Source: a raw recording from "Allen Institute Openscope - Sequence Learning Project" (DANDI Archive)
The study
Head-fixed mice passively watch three 2 s natural movie clips (A, B, C) while a two-photon microscope images four visual cortical areas at two depths each. Random-order sessions precede and follow training on a fixed A-B-C sequence. It asks whether cortical neurons come to predict a learned sequence, and whether this is common to several areas.

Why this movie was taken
One of many routine recordings, not chosen for its content. Awake male mouse 683238 (100 days old, Cux2-CreERT2;Camk2a-tTA;Ai93), lateromedial visual cortex (LM), 159 µm deep, 56 min into a training session, in the random-order part after 500 A-B-C repeats. GCaMP6f in upper-layer excitatory neurons brightens when a cell fires. Left: fluorescence. Right: same field as dF/F over each pixel's clip median, 0 to +23%, with extra smoothing. Flickering speckle is noise. 142 frames, about 0.42 s apart (4 raw frames averaged), 0-59.32 s; 1.19 µm per pixel. Authors motion-corrected it; no bleaching correction. Recorded running speed is 0 throughout. Stimuli change every 2 s (0.8, 2.8, 4.8 s...); grey screen starts at 14.8, 26.8, 32.8, 34.8, 46.9, 48.9 and 56.9 s.

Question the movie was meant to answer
Does fluorescence change in any cells or regions of this field, and if so, is it related to the clips or grey screen?

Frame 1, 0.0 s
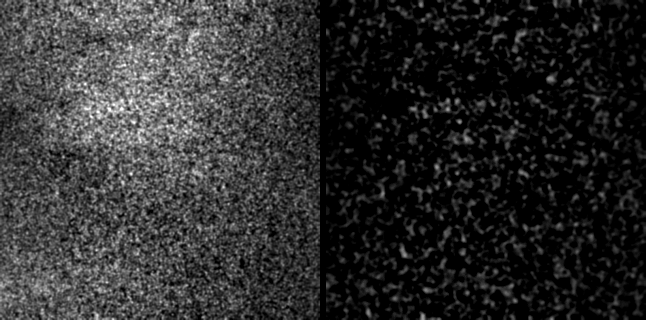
Layer 2/3 excitatory neurons of LM, a higher visual area, are being sampled here while the mouse sits still and watches clips. These pyramidal cells receive input from V1, from local neighbours and from other cortical areas. When one spikes, calcium enters through voltage-gated channels and GCaMP6f brightens, then fades over several hundred milliseconds, so a brief burst should fill a cell body for about one or two of these averaged frames. In other work, upper-layer visual responses are sparse and selective, so only a few cells may answer any one clip. After 500 A-B-C repeats, random order can break a learned expectation, and grey screen removes the patterned input. The test is whether any cell or patch of neuropil follows those changes.

At this moment a clip should be on screen, since the first listed grey period comes later, yet no neuron is clearly active: dF/F shows scattered speckle, with no convincing cell-sized transient. The loose cluster of specks within the brighter tissue is too weak to call a response. Resting fluorescence is diffuse, strongest in one broad zone without distinct somata, and probably combines neuropil, out-of-focus labelled cells and uneven expression or light collection. Its brightness therefore does not by itself indicate more firing.

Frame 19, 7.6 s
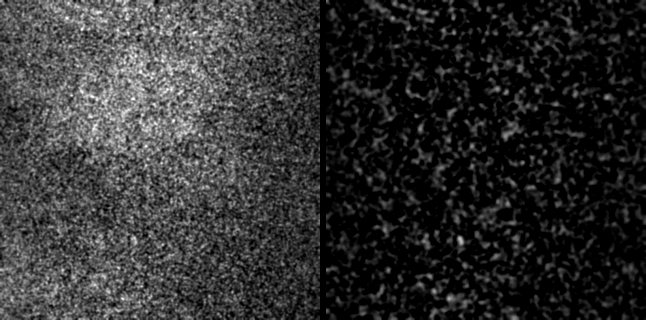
No population of LM neurons responds visibly across this stretch, although clip A restarted at 0.8, 2.8 and 4.8 s and clip B followed at 6.8 s. Repeating A instead of moving on to B breaks the trained order, so a shared visual drive or surprise signal should lift many cells or the neuropil after each restart, but dF/F remains mostly scattered speckle and the resting fluorescence keeps its broad pattern. The best candidates for single-cell firing are small, roughly soma-sized spots, including one at 5.0 s that also appears faintly in fluorescence and a weaker patch at 7.6 s. They occur in different places and barely exceed the flicker, so I would not tie them to a clip.

Faint curved bands near one edge at 7.6 s are too long to be one cell body, and probably reflect slight tissue movement rather than calcium. Sparse, selective firing could still be hidden in this noise, so silence is not established; the first grey screen has yet to come.

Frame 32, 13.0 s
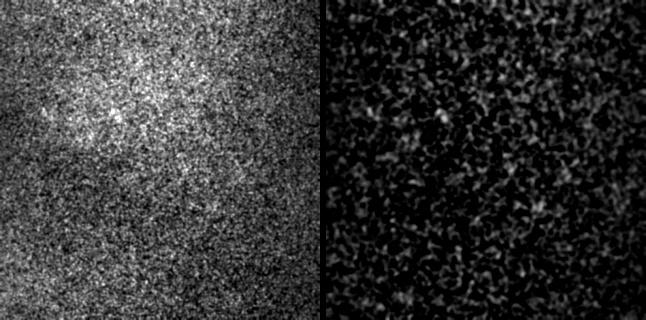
One small group of processes, or a single neuron, probably fired near 10.1 s, midway through the clip B that began at 8.8 s. In dF/F a compact spot with a streak running sideways from it stands out below the brightest tissue, and fluorescence brightens faintly in the same place. It is visible by 9.7 s, strongest at 10.1 s, weaker at 10.5 s and gone by 11.4 s, a lifetime that fits a GCaMP6f transient after several spikes. The streak could be dendrite or active neuropil. The clip B at 6.8 s brought nothing there, so one occurrence cannot show clip drive.

A second, more compact event follows at 11.8 s, about 1 s into clip C: a soma-sized spot just below the brightest tissue is intense in both signals, with a looser patch inside that tissue in the same frame. The spot is lost at 12.2 s and returns faintly at 12.6 s, so this is probably a neuron firing briefly, perhaps twice. A paired, soma-sized spot inside the brightest tissue is present at 12.6 and 13.0 s; since it appears before the 12.8 s change, that change did not start it. Background dF/F is sparser at 8.4 and 9.3 s and denser at 10.1 and 11.4 s without any cell-sized pattern, so it gives no evidence of a shared neuronal response.

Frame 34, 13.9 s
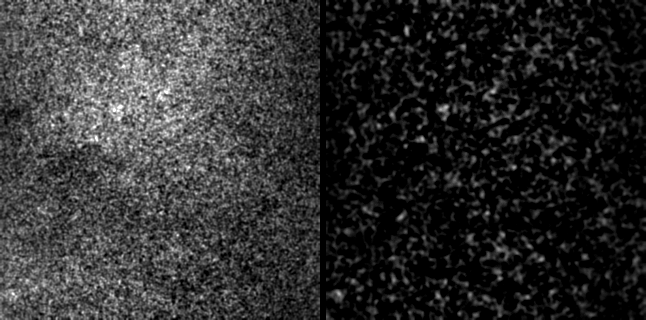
One LM neuron near the field's edge, well away from the brightest tissue, probably fired about 0.7 s into the clip A that began at 12.8 s. A compact, soma-sized spot is absent there at 13.0 s, stands clearly above the speckle in both fluorescence and dF/F at 13.5 s, and is dimmer at 13.9 s. This fast rise and slower fade are what GCaMP6f should report after a brief burst, making it a stronger candidate than the 10.1 s event. The same clip at 0.8, 2.8 and 4.8 s brought nothing at this site, so clip A does not reliably drive the cell, and spontaneous firing is as likely.

The paired spot inside the brightest tissue now looks more like a real cell: it stays in nearly the same place from 12.6 to 13.9 s, although it weakens in the middle. Its activity spans the change from clip C to clip A, so no single feature of the new clip explains it. The surrounding neuropil shows no shared rise. Fine oblique streaks at 13.9 s probably reflect tissue movement.

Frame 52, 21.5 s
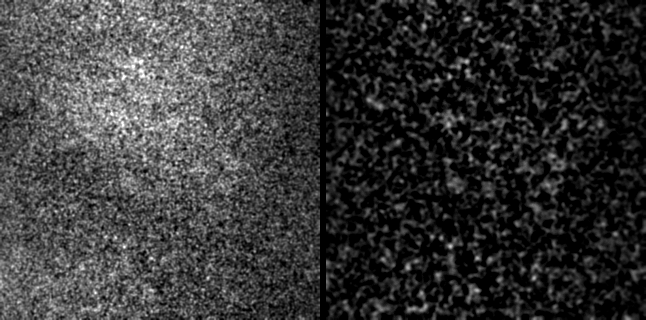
Two LM neurons probably fired together during the first clip C after grey, the clearest event so far. At 18.1 s, 1.3 s into the clip that began at 16.8 s, a soma-sized spot about 14 µm across in the brightest tissue and a smaller one well away from it are compact in both fluorescence and dF/F. Neither is present at 17.7 s; both are much dimmer at 18.5 s and lost by 18.9 s, as expected for calcium entering during a short burst and then being cleared. A feature late in the clip or shared spontaneous input could have recruited both. The next clip C, from 18.8 s, drives neither cell visibly, so any clip drive is unreliable.

A patch near the lower edge appears at 17.7 s and again at 18.9 s but not between, so it is weaker evidence. The 13.5 s neuron remained bright until 14.3 s and had faded by 14.7 s, just before grey began, so grey did not end its signal. A sharp spot at 20.2 s appears only once. Soft patches below the brightest tissue at 20.2 and 21.5 s might be active neuropil, or slight movement. Background dF/F is sparse during grey but equally sparse at 20.2 s during a clip, so it shows no grey-screen effect.

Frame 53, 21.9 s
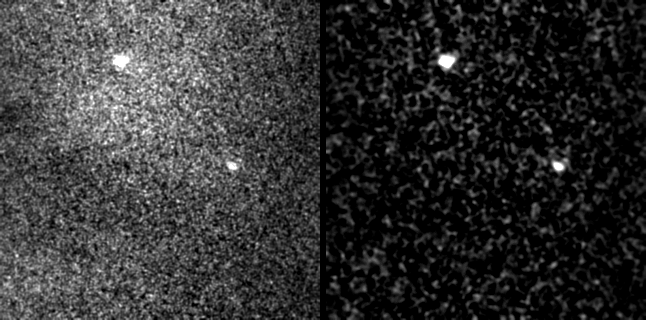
Two separate sites in LM, probably two layer 2/3 neurons, have just fired strongly, giving the clearest activity so far, and one of them has fired before. The larger site, in the brightest tissue, is the one that was active at 18.1 s; the smaller lies about 23 µm from its earlier partner, so it is probably a different cell. Neither clearly stands above the speckle at 21.5 s, yet at 21.9 s both are compact and intense in fluorescence and dF/F. A burst of spikes opening voltage-gated calcium channels would produce such a rise within one averaged frame. The smaller site is about 12 µm across, a single soma; the larger measures about 20 µm, against 14 µm at 18.1 s, so it may now include a neighbour, a dendrite or fluorescence blur.

Tissue between them stays at background, arguing against a spreading wave. The clip is C again, and the repeated cell fires about 1.1 s into it, close to the 1.3 s of its first burst. A feature in the second half of clip C is therefore a reasonable guess, although the cell stayed silent in the clip C at 18.8 s and in that at 10.8 s. The soft patches at 21.5 s are not sustained, weakening the active-neuropil reading.

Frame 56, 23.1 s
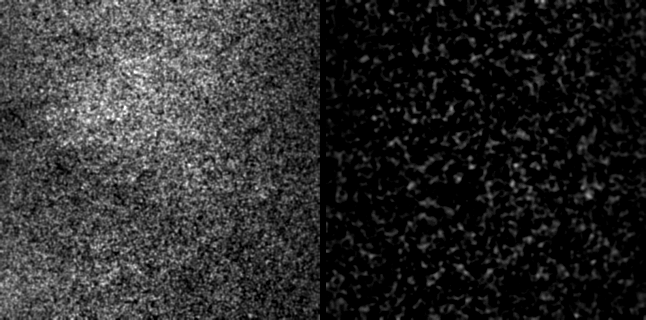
Both LM neurons have stopped bursting and are clearing their calcium, as expected after a brief volley of spikes. The smaller site is dimmer at 22.3 s and barely above the speckle by 22.7 s; the larger one is still strong at 22.3 s, shrinks to a small core at 22.7 s, and is gone at 23.1 s. This abrupt rise followed by stepwise fading in fixed places supports real GCaMP6f transients. The larger site's longer visibility probably reflects more spikes or a little continued firing, though its peak saturates the display, so decay rates cannot be compared closely.

At 22.3 s the larger site has a faint extension on one side, possibly a proximal dendrite or neighbouring cell, but its single appearance could equally be slight movement. Both signals were already falling before the 22.8 s clip change, so that change did not start the decline. No new cell or neuropil response is visible by 23.1 s.

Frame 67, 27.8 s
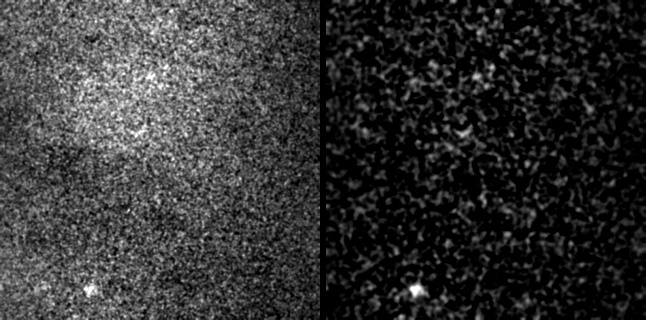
LM activity gives a first hint of a link to clip B, and then two neurons fire around the second grey screen. The site active at 10.1 s brightens faintly again at 24.0 s and at 26.1 to 26.5 s, each time about 1.2 to 1.7 s into a clip B, close to its timing in the clip B at 8.8 s. These repeats are barely above the speckle and show only because place and time are already known. An intense spot cut off by the upper border at 24.4 s, 1.6 s into the first of these clips, lasts one frame; it may be a cell just at the edge, or tissue exposed by movement.

A soma-sized patch toward the lower edge stands out in both fluorescence and dF/F at 26.9 s and is gone by 27.8 s. Grey began only about 0.1 s before that frame's time label, so late-clip spikes or a fast response to losing the clip are both possible. A second, closer to the lower edge, is absent at 26.9 s but compact and intense at 27.8 s, about 1 s into grey. With no patterned image then, spontaneous or recurrent cortical input is likelier than drive by a clip feature, though a delayed offset response or a learned expectation cannot be excluded from one event. Weaker spots within the brightest tissue at 27.8 s need to persist. Neuropil shows no shared grey response.

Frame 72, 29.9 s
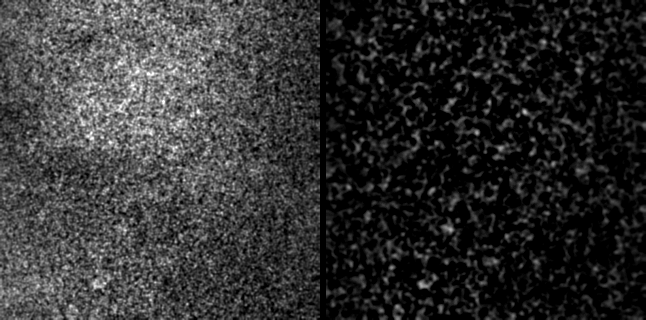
The LM neuron near the lower edge has stopped bursting and cleared its calcium: its soma-sized signal is smaller at 28.2 s and gone by 28.6 s. This stepwise fade in one place, all within grey, supports a real GCaMP6f transient. The curved spot and its neighbours in the brightest tissue vanish by 28.2 s, so they were probably noise or slight movement.

Another neuron, higher in the field, probably fired late in grey. It appears in both signals at 28.6 s, is lost in the speckle at 29.0 s, and leaves a faint patch in the same place at 29.4 and 29.9 s. The return could be a few more spikes after the 28.8 s clip change, but it barely exceeds noise. As it began before that clip, the clip cannot have started it.

The weak lower-edge spot at 29.9 s lies about one soma's width from the earlier cell, so it may be a neighbour or the same cell displaced by movement. Neuropil shows no shared response to the clip's return.

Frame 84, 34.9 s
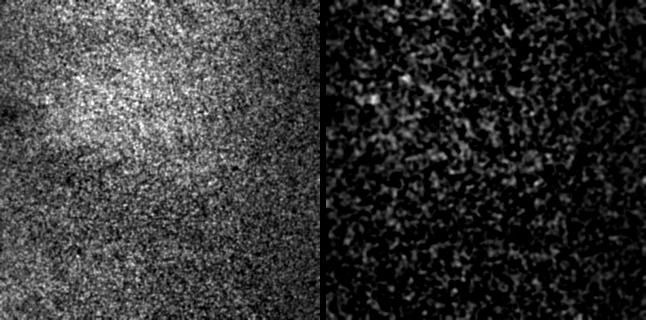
One LM neuron near the lower edge probably fired twice, in two successive clips. The weak spot at 29.9 s is lost in the speckle at 30.7 s, then returns in nearly the same place at 31.1 s, is strongest at 31.6 s in both fluorescence and dF/F, fades at 32.0 s and is nearly gone by 32.4 s. This recurrence makes it a more convincing cell and favours a neighbour of the neuron active at 27.8 s over a single displaced image. The first event came about 1.1 s into clip C, the second about 0.3 s into clip A. Different clips and different delays argue against one clip feature driving both, so spontaneous bursting is likelier.

No neuron visibly answers the grey onset at 32.8 s by 33.2 s. Late in grey, two small spots appear in the brightest tissue at 34.1 s; at 34.9 s a stronger pair lies at different sites there, visible in both signals. These may be neurons firing during spontaneous input, but each pair appears only once. At 34.9 s fluorescence also jumps across the field, most where resting tissue is brightest, in rough proportion to it. That is what a shared neuropil rise would do, but a small shift in depth could do the same. One grey period simply follows another at 34.8 s, so no new image explains it.

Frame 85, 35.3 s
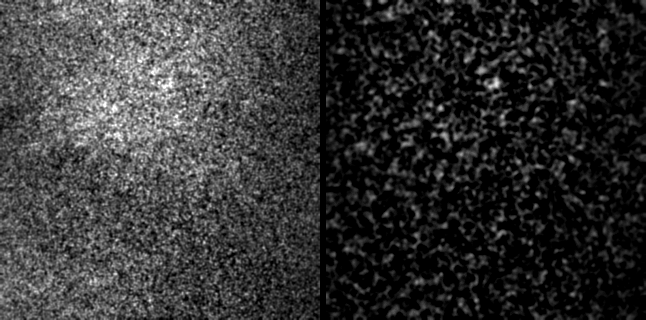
One layer 2/3 neuron in the brightest tissue probably fired in the continuing grey period. A compact, soma-sized patch that was not distinct at 34.9 s now stands above the speckle in both dF/F and fluorescence. Its dF/F signal forms a partial ring around a darker centre, as expected for a cell body because GCaMP6f is largely kept out of the nucleus, though noise could produce this shape in one frame. A weaker spot just beside it might be a neighbour or a process.

The mouse has now seen grey for about 2.5 s, and the 34.8 s boundary brought no new image, so spontaneous or recurrent cortical input is the likelier cause. A learned expectation of a clip cannot be excluded.

The 34.9 s pair is already gone, sooner than a strong GCaMP6f transient would usually clear, which weakens the case that those were firing cells. The raised fluorescence across the field, strongest in the brightest tissue, holds at nearly the same level, so it was not one frame's flicker; neuropil activity and a small depth shift both remain possible.

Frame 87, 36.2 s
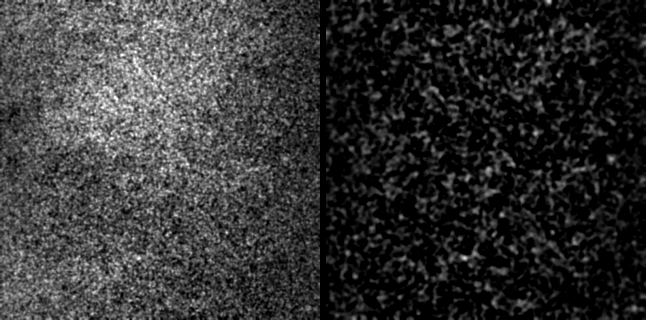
The candidate neuron in the brightest tissue has returned to baseline, so at most it fired a spike or two late in grey. Its ring-like patch stands out at 35.3 s but is lost in the speckle at 35.8 s and still absent at 36.2 s. GCaMP6f can fade that fast after very few spikes, but the strong bursts at 21.9 and 27.8 s stayed visible for at least one further frame. With no such tail, this event is less secure than I suggested, and the ring may have been noise.

At 36.2 s a small spot toward the lower edge appears in both signals. It is absent at 35.8 s and smaller than a typical soma, so it needs to persist before it counts as firing. Fine oblique streaks in the brightest tissue probably reflect slight movement.

After more than 3 s of grey, the tissue as a whole is still brighter than before 34.9 s, and still more so where it is brightest. This could be a slow neuropil rise during grey, perhaps with a change in arousal, but the first 2 s of this grey and the earlier grey periods showed nothing like it, and a slight shift in depth would look similar. No group of neurons visibly anticipates the next clip.

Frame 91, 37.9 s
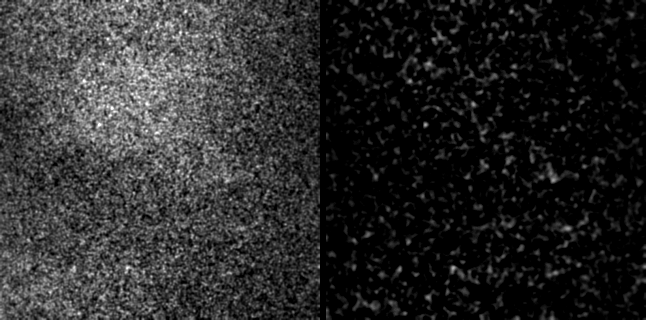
No layer 2/3 neuron gives a sustained response as grey ends, and the clip A that begins at 36.8 s brings no shared rise. The best candidate comes first: a compact, roughly soma-sized spot just below the brightest tissue stands out in both dF/F and fluorescence at 36.6 s, but is lost in the speckle at 37.0 s. A few spikes late in grey could explain it, perhaps spontaneous or anticipatory, but one frame without a decay tail cannot settle that.

About 0.6 s into the clip, at 37.4 s, two separate spots appear toward the lower edge, one near the side of the field, and neither persists at 37.9 s. They may be neurons firing briefly, but are less secure than the 21.9 s bursts. The lower-edge spot from 36.2 s also failed to persist.

The raised fluorescence that began in grey fades between 37.0 and 37.4 s, and by 37.9 s the whole field falls below its usual level. All five earlier complete showings of clip A also ended dimmer, and dim tissue falls nearly as much as bright. A calcium signal should be larger where labelled tissue is brighter, so less screen light reaching the detector is likelier than neuropil suppression.

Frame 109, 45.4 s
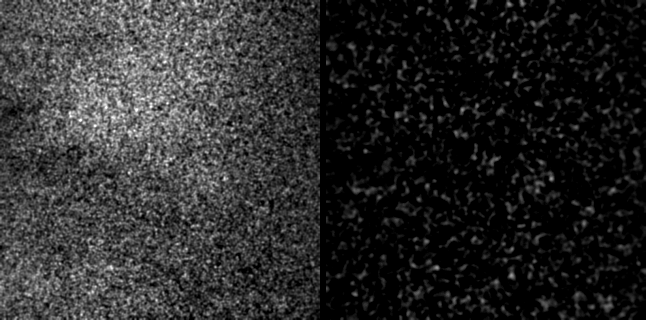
Two separate LM sites, probably two layer 2/3 neurons, fired during the clip B that began at 42.9 s, shortly after a third candidate. The third comes first: a patch just below the brightest tissue emerges at 43.3 s, is clear in both signals at 43.8 s, and is gone by 44.2 s. At 44.2 s, 1.3 s into the clip, one site in the brightest tissue and one toward the lower edge are compact and strong in both dF/F and fluorescence. The lower one stays bright at 44.6 s while the upper one is nearly lost, and both have cleared by 45.4 s. Spikes opening calcium channels, followed by GCaMP6f decay, fit this sequence, best at the lower site. The weaker patch beside the upper site could be a neighbour or a process.

Neither of the pair was active in the four earlier B clips, so a feature of clip B does not reliably drive them; weak drive or shared spontaneous input could have recruited both. As at 21.9 s, tissue between them stays at background, suggesting sparse co-activity rather than a spreading wave. The patch seen at 10.1 s, which brightened faintly in the B clips at 22.8 and 24.8 s, gives no clear response to this one. The clip C starts at 38.8 and 40.9 s brought no visible shared response.

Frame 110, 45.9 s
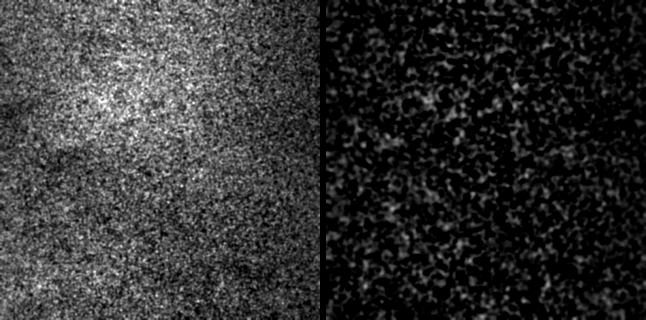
No LM neuron visibly starts a strong burst about 1 s into the clip B that began at 44.9 s. Neither of the cells active at 44.2 s shows a second burst with this repeat of the same clip, so that clip alone is not enough to fire them. The site active at 10.1 s is again faintly raised, about 1 s into clip B as in several earlier showings, but it only just exceeds the flicker. Other soft clumps in and below the brightest tissue are irregular and have no clear counterpart in fluorescence.

Background dF/F thickens across most of the field within one frame, in dim as well as bright tissue. A shared neuropil rise could do this, but every earlier clip B also began dim and brightened about half a second in. Because such swings are nearly as large in the dimmest tissue as in the brightest, screen light reaching the detector is likelier than calcium. Weak or single-spike firing would be hidden in this noise.

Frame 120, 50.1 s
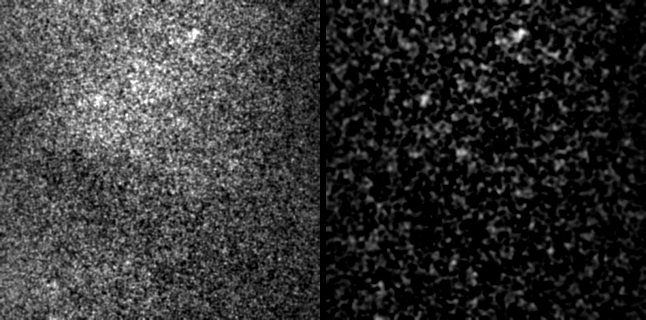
One neuron near the side edge of the lower field fired at 46.3 s, 1.4 s into clip B and before grey. Its soma-sized spot, about 14 µm across, is absent at 45.9 s, intense in both signals at 46.3 s and almost lost at 46.7 s. A spot cut off by the upper border brightens in the same frame, in the place that flashed at 24.4 s, 1.6 s into an earlier clip B; repetition at nearly the same clip time makes a cell at that border more credible.

Another layer 2/3 neuron near the lower edge then fired strongly around grey onset at 46.9 s. It is absent at 46.7 s, compact and intense at 47.1 s, dimmer at 47.5 s and nearly gone by 48.0 s. Its timing allows an offset response to losing the clip, but also late-clip or spontaneous spikes. A soma-sized event also followed grey onset at 26.9 s, at another site, but the onsets at 14.8 and 32.8 s brought no clear counterpart, so this is not a consistent grey response.

A small spot at 48.4 s lasts one frame. By 50.1 s, about 3 s into continuous grey, a site near the upper edge that was already faint at 49.6 s stands out in both signals, probably a neuron recruited by spontaneous or recurrent input; anticipation of the next clip cannot be excluded. A smaller spot in the brightest tissue is tentative.

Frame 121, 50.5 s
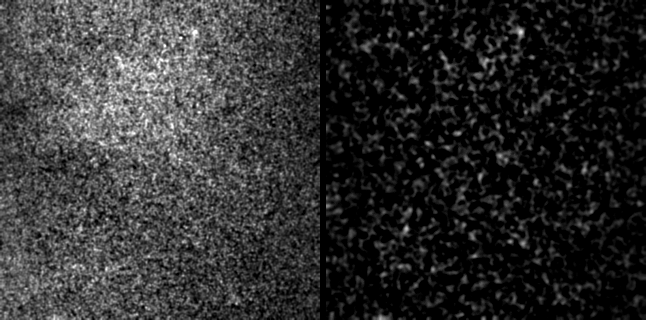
The neuron near the upper edge has probably stopped bursting and is clearing its calcium, still about 3.6 s into continuous grey. Its signal shrinks to a smaller, dimmer core in the same place in both dF/F and fluorescence. That partial fade makes a real GCaMP6f transient likelier. Since the next clip is not due until 50.9 s, no new image drove it; spontaneous or recurrent input remains the likeliest cause, with anticipation still possible.

The smaller site in the brightest tissue is already lost in the speckle, so it could have been a spike or two, or noise. A patch cut off by the lower edge is faint at 50.1 s and somewhat clearer now in both signals. It may be another neuron firing late in grey, though tissue movement at the border could also expose it. Neuropil shows no shared rise.

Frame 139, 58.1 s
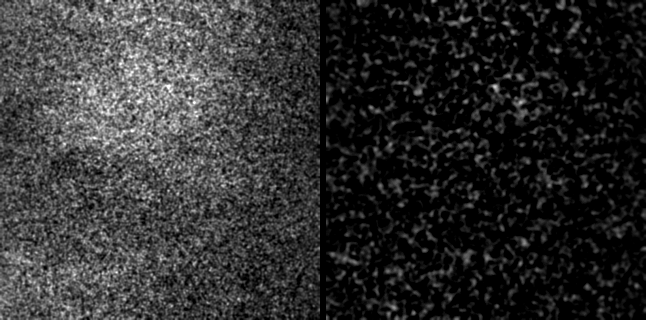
One LM neuron at the side edge of the lower field now answers clip B repeatedly. The cell that fired at 46.3 s fires again at 54.3 s and at 56.0 to 56.4 s, strongest 1.4 to 1.5 s into each of these last three B clips and silent between them. The spot at the upper border brightens at 54.3 and 56.4 s too, as it did in two earlier B clips, and the 10.1 s site is faintly raised at 54.3 s. Repeats at one place and one moment of one clip point to drive by a feature late in clip B; the side-edge cell's failure in the first five B clips suggests that adaptation, arousal or chance gates it.

Other cells are less consistent. The smaller cell of the 21.9 s pair brightens again at 52.2 s, 1.3 s into clip C, close to its earlier 1.1 s. Nearer the lower edge, a compact spot at 53.9 s lasts one frame, 1 s into clip B. Another toward the lower edge at 56.8 s, just before grey at 56.9 s, is intense for one frame only.

The upper-edge neuron and the lower-edge patch from 50.5 s have cleared by 51.7 s, leaving the patch uncertain. At 58.1 s, about 1.2 s into grey, one small spot in the brightest tissue appears in both signals, a tentative spontaneous event.

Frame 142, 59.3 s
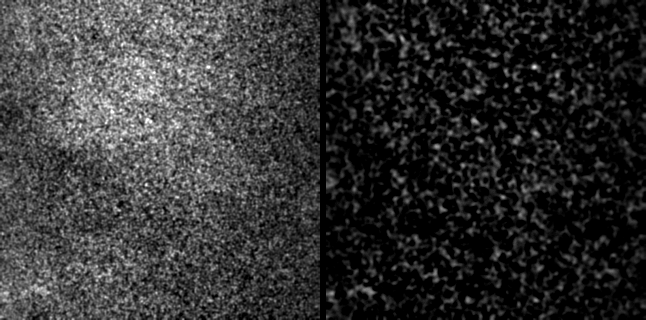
Two layer 2/3 neurons in the lower corner of the field, at its side edge, probably fired as grey ended. At 58.5 s neither clearly stands out, but at 58.9 s an intense spot at the border and a weaker patch beside it appear in both signals. By 59.3 s the border spot has nearly gone while its neighbour lingers faintly, as GCaMP6f decay would predict. The border spot lies within a soma's width of the neuron that fired at 13.5 s in clip A, and the patch is in the place active at 53.9 s in clip B, so both are probably cells seen before, now firing without those clips. Clip C was due at about 58.9 s, leaving little time for a visual response, so spontaneous or anticipatory spikes late in grey are likelier.

The 58.1 s spot is gone by 58.5 s, so it was probably noise. A new spot at 59.3 s is smaller than a soma and untested by later frames.

Over the whole minute, the movie supports sparse, brief firing at scattered sites. Most follow no clip or grey consistently, but two sites below the brightest tissue respond selectively to clip B, about 1 to 1.5 s after it starts, in some showings and not others. No shared neuropil response to the clips is established.

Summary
Layer 2/3 pyramidal neurons in LM combine input from V1, neighbouring cells and other cortical areas. Their spikes admit calcium, which GCaMP6f reports as a fast rise and slower fade. In this minute the cells fired sparsely and briefly at scattered sites over a noisy background.

Early events at 10.1, 11.8 and 13.5 s were modest. At 18.1 s, in clip C, two distant cells fired together; one of them fired again with a new partner at 21.9 s, also in clip C, and that partner returned at 52.2 s in a third clip C. A lower-edge neuron fired during grey at 27.8 s and a probable neighbour at 29.9 and 31.6 s. Two sites were active together at 44.2 s. A side-edge neuron fired at 46.3, 54.3 and 56.4 s, each time late in clip B. Other bursts came at 47.1 s near grey onset, 50.1 s deep in grey and 58.9 s as grey ended.

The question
Yes, fluorescence changes in individual cells, and in a few sites it is related to the clips. The side-edge neuron fired 1.4 to 1.5 s into three of eight B clips and in none of 21 presentations of A, C or grey. The 10.1 s site was raised about 1 to 1.7 s into five of eight B clips, mostly faintly, and in none of the others. Both exceed what shuffled clip labels give anywhere in the field. A spot at the upper border brightened late in four B clips, but the edge makes it less secure. The two clip C cells fired in two of eight showings each, which is suggestive only. No site followed clip A or grey consistently.

The field as a whole also brightens and dims with each clip, reproducibly for A, B and C. Dim tissue swings nearly as much as bright, and the dimmest tissue in four other recordings, including other mice and another area, follows similar profiles, so screen light reaching the detector is likelier than neuropil. From 34.9 to 37.0 s, mostly in grey, fluorescence rose in proportion to resting brightness, as neuropil activity or a depth shift would do. One minute with no pre-training comparison cannot test learned prediction. Weak firing is missed: in population imaging, often under 10% of single spikes and about 20 to 30% of spike pairs are detected [PMC8060029].

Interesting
1. The clip B sites respond at a fixed time but only in some showings. In V1, natural movies evoke sparse spiking episodes that are precise in time but stochastic [PMC8397750], and the same may hold here. The side-edge cell responded only in the last three B clips, so adaptation or arousal could gate it. I am fairly sure of the B selectivity. Test all B showings in the session, against preceding clip and pupil size.

2. Pairs about half the field apart fired together at 18.1 and 21.9 s, both 1.1 to 1.3 s into clip C, and shared one cell. A common feature preference or shared input could explain this; chance is possible. Test pairwise correlations over the session within and across clips.

3. Neurons fired well into grey, at 27.8 and especially 50.1 s, and the whole field brightened within continued grey from 34.9 s. This could be spontaneous recurrent activity, arousal-related or anticipatory. The cell firing is fairly secure, its meaning is not, and the field-wide rise may be optical. Compare grey periods before and after training, using pupil size and a calcium-insensitive label to exclude depth shifts.

